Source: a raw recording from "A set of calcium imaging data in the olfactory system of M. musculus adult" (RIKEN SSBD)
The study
Two-photon GCaMP imaging at several levels of the adult mouse olfactory system, comparing activity during nasal airflow (natural breathing, artificial sniffing or continuous flow) and during odors at several dilutions.

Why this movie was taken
It is one trial of a concentration series with benzaldehyde and valeraldehyde mixtures and blanks. The living mouse is tracheotomized, with artificial sniffing, one cycle per 0.6 s (inferred). GCaMP3 reports calcium in mitral/tufted cells, probably their dendrites in glomeruli (inferred). The odor is a mixture containing benzaldehyde, 1:100 (from the file label; proportions unknown). Stimulus times are not recorded; onset near 55 s is inferred from sampled trials of the series; the end is unknown. Both panels show the same 509 x 24 µm strip, 0.66 µm per displayed pixel. Top: fluorescence, lightly smoothed. Bottom: dF/F against the mean of 48-53 s, 4 µm blur: black no change, red +30%, yellow +80%, white +150% or more, blue -25%, cyan -50%. 207 frames, 0.106 s apart, each the mean of 3 scans, cover 48.0-69.8 s of a 73 s recording. There is no motion or bleaching correction, so shifts can mimic changes; detector offset is not subtracted.

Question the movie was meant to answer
Does fluorescence along the strip change around the odor period or with the sniff cycle, and if so where, when and in which direction?

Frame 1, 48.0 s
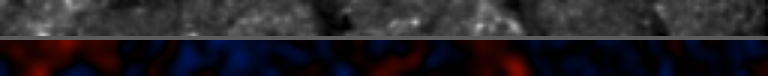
Mitral and tufted cells, the output neurons of the olfactory bulb, are idling before the odor. The strip probably cuts through several neighbouring glomeruli: textured GCaMP3-bearing patches, roughly the width of mouse glomeruli, are separated by dark gaps that could be periglomerular cell bodies, unlabelled neuropil or blood vessels. In each glomerulus, axons of sensory neurons expressing one odorant receptor release glutamate onto the apical tufts of its own mitral and tufted cells, while local interneurons inhibit both sides. Depolarization and spikes bring calcium into the tufts, so GCaMP3 brightens; inhibition can lower it only if the cells have some ongoing activity.

Artificial sniffing draws air through the nose independently of the animal's breathing, and airflow alone can drive some sensory neurons, as known from other work. The experiment asks what the benzaldehyde mixture adds, and in which glomeruli.

At this moment GCaMP3 is modestly above its own baseline mean in a few patches, notably at one end of the strip and beside a dark gap near the middle, and slightly below it in others. These weak, mixed deviations fit spontaneous or sniff-linked activity, but a single frame cannot separate that from noise or small tissue movements.

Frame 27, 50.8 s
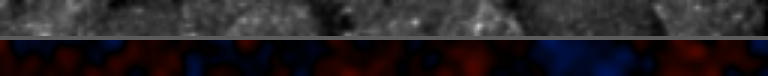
Before the odor, the mitral and tufted cells already follow the airflow, glomerulus by glomerulus. In the near-end patch GCaMP3 swings between about +8% and -7% with highs at 48.5, 49.1, 49.7, 50.2 and 50.9 s, one per 0.6 s sniff cycle. The adjoining patch swings more weakly and nearly in step, the patch just before the central gap does roughly the opposite, and the far-end glomerulus runs ahead of the near-end one, with highs near 48.4, 49.0, 49.5, 50.1 and 50.7 s.

Whole patches changing together, with limits near the dark gaps, make pixel noise a weak explanation, and the regular return points to the artificial sniff. Probably each airflow pulse excites some sensory axons, with glomeruli differing in timing through receptor sensitivity and local inhibition. A blank trial of the series shows a similar near-end ripple throughout, so it needs no odor. Small sniff-linked depth movements could add to it. Nothing builds up, so there is no sustained response yet.

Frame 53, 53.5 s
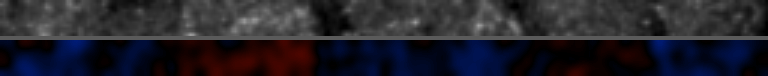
The mitral and tufted cells still follow airflow, with no odor response added. In the glomerular patch just before the central dark gap, GCaMP3 peaks at about +5-7% at 51.7, 52.3, 53.0 and 53.5 s and dips to about -3% in between, one peak per 0.6 s cycle. The far-end glomerulus swings just as regularly but peaks when the pre-gap patch is low, near 51.4, 51.9, 52.5 and 53.1-53.2 s.

Repetition in every cycle makes sniff locking the best reading, with these two glomeruli about 0.4 of a cycle apart. Probably their sensory inputs or local inhibition differ in timing. The near-end patch keeps the same rhythm, at about +6% to -9%, nearly opposite to the pre-gap patch, while the patch beside the far end peaks with the pre-gap one.

The strip hardly shifts sideways with the sniff, so lateral movement explains little of this; small depth movements remain possible, and a dip need not mean inhibition. No patch holds a rise.

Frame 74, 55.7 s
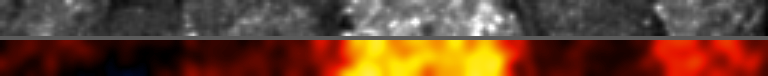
The mitral and tufted cells of one glomerulus, just beyond the central dark gap, are now responding strongly, probably to the benzaldehyde mixture reaching their receptor neurons. GCaMP3 there stays near baseline through 55.3 s, is modestly up at 55.4 s and reaches roughly +70-75% by 55.7 s, far above the earlier ripple. Its fine bright processes brighten almost in place, and the whole patch rises together up to its dark borders, so tissue movement is an unlikely cause.

The far-end glomerulus follows about a tenth of a second later, near baseline at 55.4 s and about +28% at 55.7 s, while the patch between these two barely changes. This argues against a uniform brightness artifact and suggests receptor-specific input. A lower-affinity receptor or stronger local inhibition could explain the weaker, later rise. Small increases before the gap and at the near end remain close to the ripple.

The timing supports odor onset near 55 s, with recruitment in about one sniff cycle. Shared glutamate input and dendritic coupling, known from other work, probably synchronize the tufts within each glomerulus.

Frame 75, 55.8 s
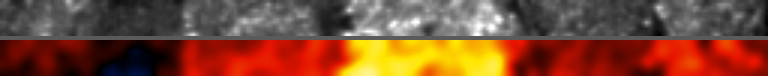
The mitral and tufted cells of a third glomerulus, just before the central dark gap, have now joined the response: GCaMP3 there climbs from about +9% to +26% in a tenth of a second. The small rise seen there just before was probably the start of this one. It brightens right up to its far border, where the adjoining patch stays near baseline, so light spreading from the strongest glomerulus is an unlikely cause.

The strongest glomerulus gains only slightly, to about +80%, its steep rise apparently over for now, and the far-end one pauses near +28%. The patch between those two, quiet a moment ago, steps up from about +6% to +17%, well above its earlier ripple, so it is probably weakly recruited too. Recruitment is therefore staggered, probably because receptor affinity and local inhibition set how soon each glomerulus fires. The pre-gap rise also falls about four sniff cycles after this patch's high at 53.5 s, so odor may be amplifying its airflow-timed input.

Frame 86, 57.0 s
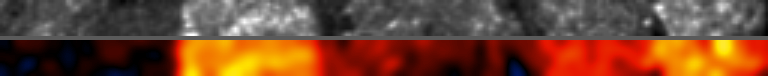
The odor response is passing from one glomerulus to another. In the mitral and tufted cells just beyond the central gap, GCaMP3 peaks near +95% at 56.0 s and falls to about +10-15% by 57.0 s. Just before the gap it climbs from about +26% to nearly +100% at 56.5-56.6 s, dips to +54% at 56.9 s and is at +60% by 57.0 s. The processes brighten and dim in place, arguing against movement.

GCaMP3 decays over hundreds of milliseconds, so the first glomerulus's firing has probably dropped sharply. Its neighbours stay active, so loss of odor is unlikely; receptor adaptation, feedback inhibition or depolarization block could explain it. In a 1:2700 trial of the same series both glomeruli stay active side by side, so the collapse probably depends on the high concentration, and activity next door is not by itself enough to silence this one. The fall has two steep steps about one sniff apart, compatible with sniff-timed drive.

The far-end glomerulus resumes climbing, reaches about +58% and holds. The patch beside it pulses to about +30% at 56.5 and 57.0 s, so its recruitment is clear though weaker. The near-end patch still ripples around baseline.

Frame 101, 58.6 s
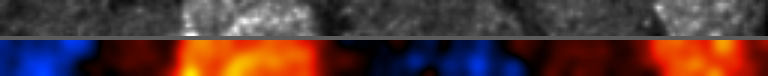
The mitral and tufted cells have split into a sustained group and a silenced group. Just before the central gap, GCaMP3 still pulses with the sniff, but each high and low is weaker: highs fall from about +80% at 57.2 s to +60% at 58.4 s, with lows near 57.5 and 58.2 s. Each sniff probably renews odor input while GCaMP3's slow decay bridges the pulses. The far-end glomerulus sags to about +41%, and its neighbour keeps pulsing, to about +20% at 57.6 and 58.2 s, with a low near +7%.

The first responder does not just recover: its side away from the central gap drops below baseline from 57.5 s and lies 7-9% under it by 58.6 s, and the small sniff ripple it had before the odor disappears. The near-end patch, which never clearly rose, sinks too, its sniff-timed lows deepening from about -10% to -15%. The blank trial keeps both ripples and shows no such sinking, so slow drift or movement alone is unlikely. Ongoing, airflow-driven firing has probably been shut down, by interneurons or by loss of sensory input; in other work on these cells, suppression nearly always came with reduced glutamate input (PMC8059884).

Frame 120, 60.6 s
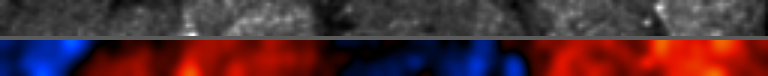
The mitral and tufted cells just before the central gap are losing their response, while the far-end glomerulus largely keeps its own. GCaMP3 before the gap falls from about +50% to +20%, in sniff-timed swings rather than smoothly: it recovers at 59.0, 59.6 and 60.3 s and drops at 59.4, 60.0 and 60.6 s. The far-end glomerulus eases only to about +33%, so odor is probably still present; receptor adaptation or growing local inhibition could be weakening this glomerulus's sniff-driven input.

The patch beside the far end pulses at the sniff rate, up to about +20% at 58.9, 59.4, 60.0 and 60.6 s and down to +5-8% between, with swings opposite to those before the gap. The two inputs probably peak at different sniff phases. On the near-end side of the pre-gap glomerulus, another patch begins to pulse, to about +20% by 60.4 s. A similar ripple appears there in the blank, so this may be airflow drive returning rather than a new odor response.

Suppression persists in the first responder and near-end patch, whose sniff ripple is now small. The near-end dip remains during the pre-gap high at 59.6 s, so it is not tied to that glomerulus's lows.

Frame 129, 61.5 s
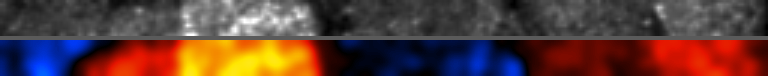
The mitral and tufted cells just before the central gap have abruptly fired up again. GCaMP3 there makes only small sniff-timed swings, to about +29% at 60.9 s and +14% at 61.1 s, then leaps from about +29% at 61.3 s to +66% at 61.5 s. Its processes brighten in place up to sharp borders while the first responder across the gap stays suppressed, so movement or a general brightness change is unlikely.

Such fast recovery argues against fixed receptor adaptation alone. In the other odor trials of this series the glomeruli also change abruptly between about 61.2 and 62.2 s, some collapsing and some starting to fire, so a common stimulus event, most likely the end of the odor, is the best explanation. Falling concentration could release this glomerulus from inhibition or depolarization block; glomeruli that fire at odor offset are known from other work (PMC13066794). The far-end glomerulus, slipping from about +32% to +28%, may be starting to lose its drive.

The patch beside it dips near 61.0 and 61.6 s, close to the pre-gap highs, keeping the opposite sniff timing. Near-end suppression persists.

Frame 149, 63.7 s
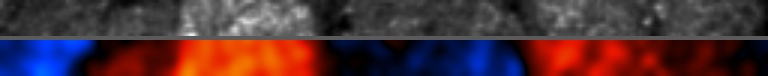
The far-end glomerulus is now losing its response, while the mitral and tufted cells just before the central gap keep firing in pulses. GCaMP3 at the far end falls from about +28% to +14% by 62.4 s, then flattens with a sniff ripple around +7-17%; this decay fits the probable end of the odor near 61.5 s. Before the gap GCaMP3 pulses once per sniff, with highs of about +72% at 61.7 s, +61% at 62.1 s, +71% at 62.8 s and +77% at 63.3 s and lows of +27-46%. Airflow-timed drive therefore continues after the reactivation, perhaps from odor lingering in the nose or from cells released into a more excitable state; a single rebound does not explain it.

The patch beside the far end pulses at the opposite phase, with highs growing from about +12% at 62.0 s to +17% at 63.1 s and +24% at 63.7 s. Release from inhibition or an odor-offset response could enlarge these pulses.

The near-end patch sinks a little further, from about -13% to -19%, and its sniff ripple is almost gone. Suppression in the first responder is essentially unchanged.

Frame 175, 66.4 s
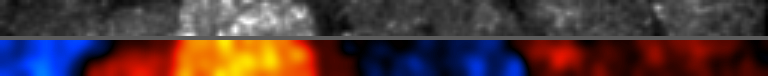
The mitral and tufted cells have settled into a repeating, sniff-timed pattern. Just before the central gap GCaMP3 peaks every 0.6 s, at about +74% at 64.0 s easing to +60% by 66.4 s, with lows near +35-40% between. The weaker patch on its near-end side swings almost in step, between about +6% and +22%; the dark gap on the other side of the glomerulus hardly pulses, so scattered light is not the main cause, and shared timing is more likely.

The patch beside the far end pulses at the opposite phase, reaching about +27% at 64.8 s and +30% at 65.5 and 66.1 s with lows near +10%. This steady recurrence speaks against a single offset transient. Its swings cover the whole patch and are several times larger than in the blank, while the strip hardly shifts sideways, so sniff-timed input is a better explanation than movement, though small depth movements cannot be excluded.

The far-end glomerulus ripples between about +5% and +15%, its decline nearly over. Suppression in the first responder and near-end patch barely varies with the sniffs. Both have lost the ripple they had before the odor, so airflow-driven firing has probably stopped there, through sustained inhibition or lost sensory input; the blank shows no comparable drift.

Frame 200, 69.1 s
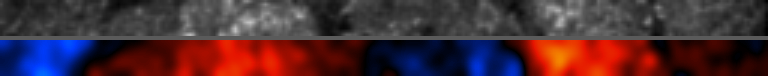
The mitral and tufted cells just before the central gap are slowly losing drive while keeping their sniff rhythm. GCaMP3 highs there fall from about +60% at 66.4 s to +54% at 67.6 s and +49% at 68.2 and 68.7 s, and the lows from about +33% to +24% at 69.1 s. The decline runs through successive cycles, so sampling does not create it. Clearing of the remaining odor, sensory adaptation or deepening inhibition could cause it.

The patch beside the far end does the reverse and does not decline, peaking at about +30% in each cycle and at +32% at 69.1 s, with lows of +11-15%. The far-end glomerulus ripples weakly, nearly in step with the pre-gap one. Such constancy beside a fading neighbour shows that each glomerulus follows its own course even when the sniff is the same. Whole-patch swings much larger than in the blank favour a real sniff-timed response beside the far end.

Near-end suppression stays at about -20% and the first responder at -3% to -9%, outlasting its activity by over ten seconds. No further abrupt change follows the one near 61.5 s.

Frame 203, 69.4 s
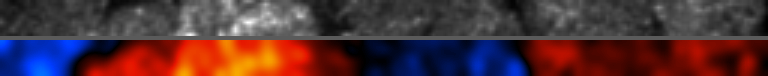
The mitral and tufted cells just before the central gap receive another pulse of drive as those beside the far end fall. Over about half a sniff cycle, GCaMP3 before the gap rises from about +24% to +42%, mostly after 69.2 s, with its processes brightening in place. The patch beside the far end drops steadily from about +32% to +13%, while the far-end glomerulus gains to about +14%. The whole reversal takes about 0.3 s, so sniff-timed input probably still drives the pre-gap cells.

The drop beside the far end loses a little over half the signal in 0.3 s. GCaMP3 decay times near 0.2 s have been measured in other cells (PMC4630588), so a brief burst of calcium that has ended can explain this fall without movement.

The pre-gap high is lower than those one and two cycles earlier, which reached about +45-50%, so the slow loss of drive continues. Near-end and first-responder suppression persists through the reversal.

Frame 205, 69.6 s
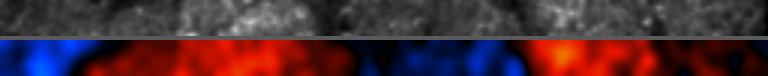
The mitral and tufted cells before the central gap now let their pulse decay while those beside the far end return to their high state, completing almost one full sniff cycle since 69.1 s. GCaMP3 before the gap falls from about +42% to +24%, its processes dimming in place. That loss, about two fifths in 0.2 s, runs at nearly the same rate as the fall beside the far end half a cycle earlier. Both are probably limited by calcium clearance and GCaMP3 itself, so both fit brief bursts of sniff-driven calcium entry that have ended.

The patch beside the far end climbs from about +13% to +28%, fastest after 69.5 s, while the far-end glomerulus dims to about +5%. Late sniff-phase input probably drives the rise. Opposite changes across their border could include a little movement in depth, but lateral shifts are far too small to produce them.

Near-end and first-responder suppression hardly changes across this cycle, so it probably reflects sustained inhibition or reduced drive.

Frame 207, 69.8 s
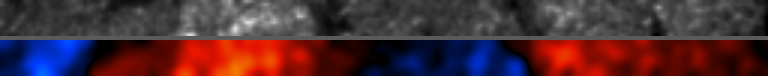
The mitral and tufted cells before the central gap begin another sniff-timed pulse, about 0.6 s after the upswing that started near 69.2 s. GCaMP3 there is still falling slightly, to about +22%, until 69.7 s, then rises to about +31%, brightest in the same processes that lit up one cycle earlier. The repeat at the sniff interval, here followed without gaps, again supports airflow-timed drive.

The patch beside the far end holds its high until 69.7 s, then slips from about +29% to +21%, while the far-end glomerulus gains to about +10%. Their opposition thus repeats as regularly as the pre-gap pulse, as expected if neighbouring glomeruli answer different phases of the sniff.

Near-end and first-responder suppression remains steady. Nearly 15 s after the inferred onset, pulsing and silent glomeruli still coexist. Since the odor probably ended near 61.5 s, this likely reflects odor lingering in the nose or lasting after-effects in the circuit.

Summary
In each olfactory glomerulus, sensory axons carrying one receptor type excite the tufts of its mitral and tufted cells, while interneurons restrain them; GCaMP3 reports the resulting calcium. From 48 to 55 s the glomeruli showed only small ripples, one per 0.6 s sniff cycle, each at its own phase. From about 55.4 s the first responder, just beyond the central gap, rose, peaking near +95% at 56.0 s. The far-end glomerulus followed, to about +58%, and the pre-gap one reached nearly +100% at 56.5 s.

The groups then diverged. The first responder collapsed to about +10-15% by 57.0 s, stayed partly below baseline from 57.5 s and lost its sniff ripple; the near-end patch sank to about -20% and lost its ripple too. The pre-gap glomerulus pulsed with every sniff, weakened to about +20% by 60.6 s, reactivated abruptly near 61.4 s and then declined slowly. The far-end one fell from about +30% to +14% by 62.4 s, while its neighbour kept pulsing at the opposite sniff phase, to about +30%. Probably receptor affinity, adaptation and inhibition together set these different courses, but the movie cannot separate them.

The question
The movie largely answers it. Fluorescence changes around the inferred odor onset: it rises in the first responder, pre-gap and far-end glomeruli between 55.4 and 56.6 s (see 55.8 s), then falls below baseline in the first responder and near-end patch (60.6, 69.1 and 69.8 s). A blank trial shows sniff ripples but none of these large rises and no lasting fall, so odor is the likely cause and simple drift an unlikely one. Sniff locking is clear in period: ripples recur every 0.6 s before the odor, and the pulses before the gap and beside the far end do so after it, about half a cycle apart by the end. Lateral movement is too small to explain the latter; depth movement cannot be excluded. The odor probably ended near 61.5 s, because the other odor trials examined also change abruptly at 61.2-62.2 s, but neither stimulus nor sniff was recorded and there is only one trial at this dilution.

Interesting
1. The first responder switches from the earliest strong activation to lasting silence, yet at 1:2700 it stays active for about six seconds. High concentration may shut down its sensory input, or inhibition may overtake it; in other work suppressed calcium usually came with suppressed glutamate input (PMC8059884). I am confident of the reversal, unsure of its cause. Imaging glutamate release or sensory axons in the same glomerulus, across dilutions, would separate these.

2. The pre-gap glomerulus reactivates within about 0.3 s near 61.4 s, after weakening. It probably escapes inhibition or depolarization block as odor concentration falls. In the 1:300 valeraldehyde trial the first responder likewise starts firing again, near 62.2 s. I am confident of the event, moderately of its link to odor end, and have low confidence in the mechanism. Repeated trials with recorded odor and airflow, plus voltage recording or local GABA-receptor block, would test it.

3. The near-end patch is suppressed without a clear preceding response and loses its airflow ripple, which the blank keeps. Lateral inhibition, which could sharpen contrast between glomeruli, or odor inhibition of its own sensory neurons could do this. Confidence is fairly high in the dip, low in the cause. Imaging its sensory axons, and optogenetically activating the neighbouring glomeruli alone, would test the two.

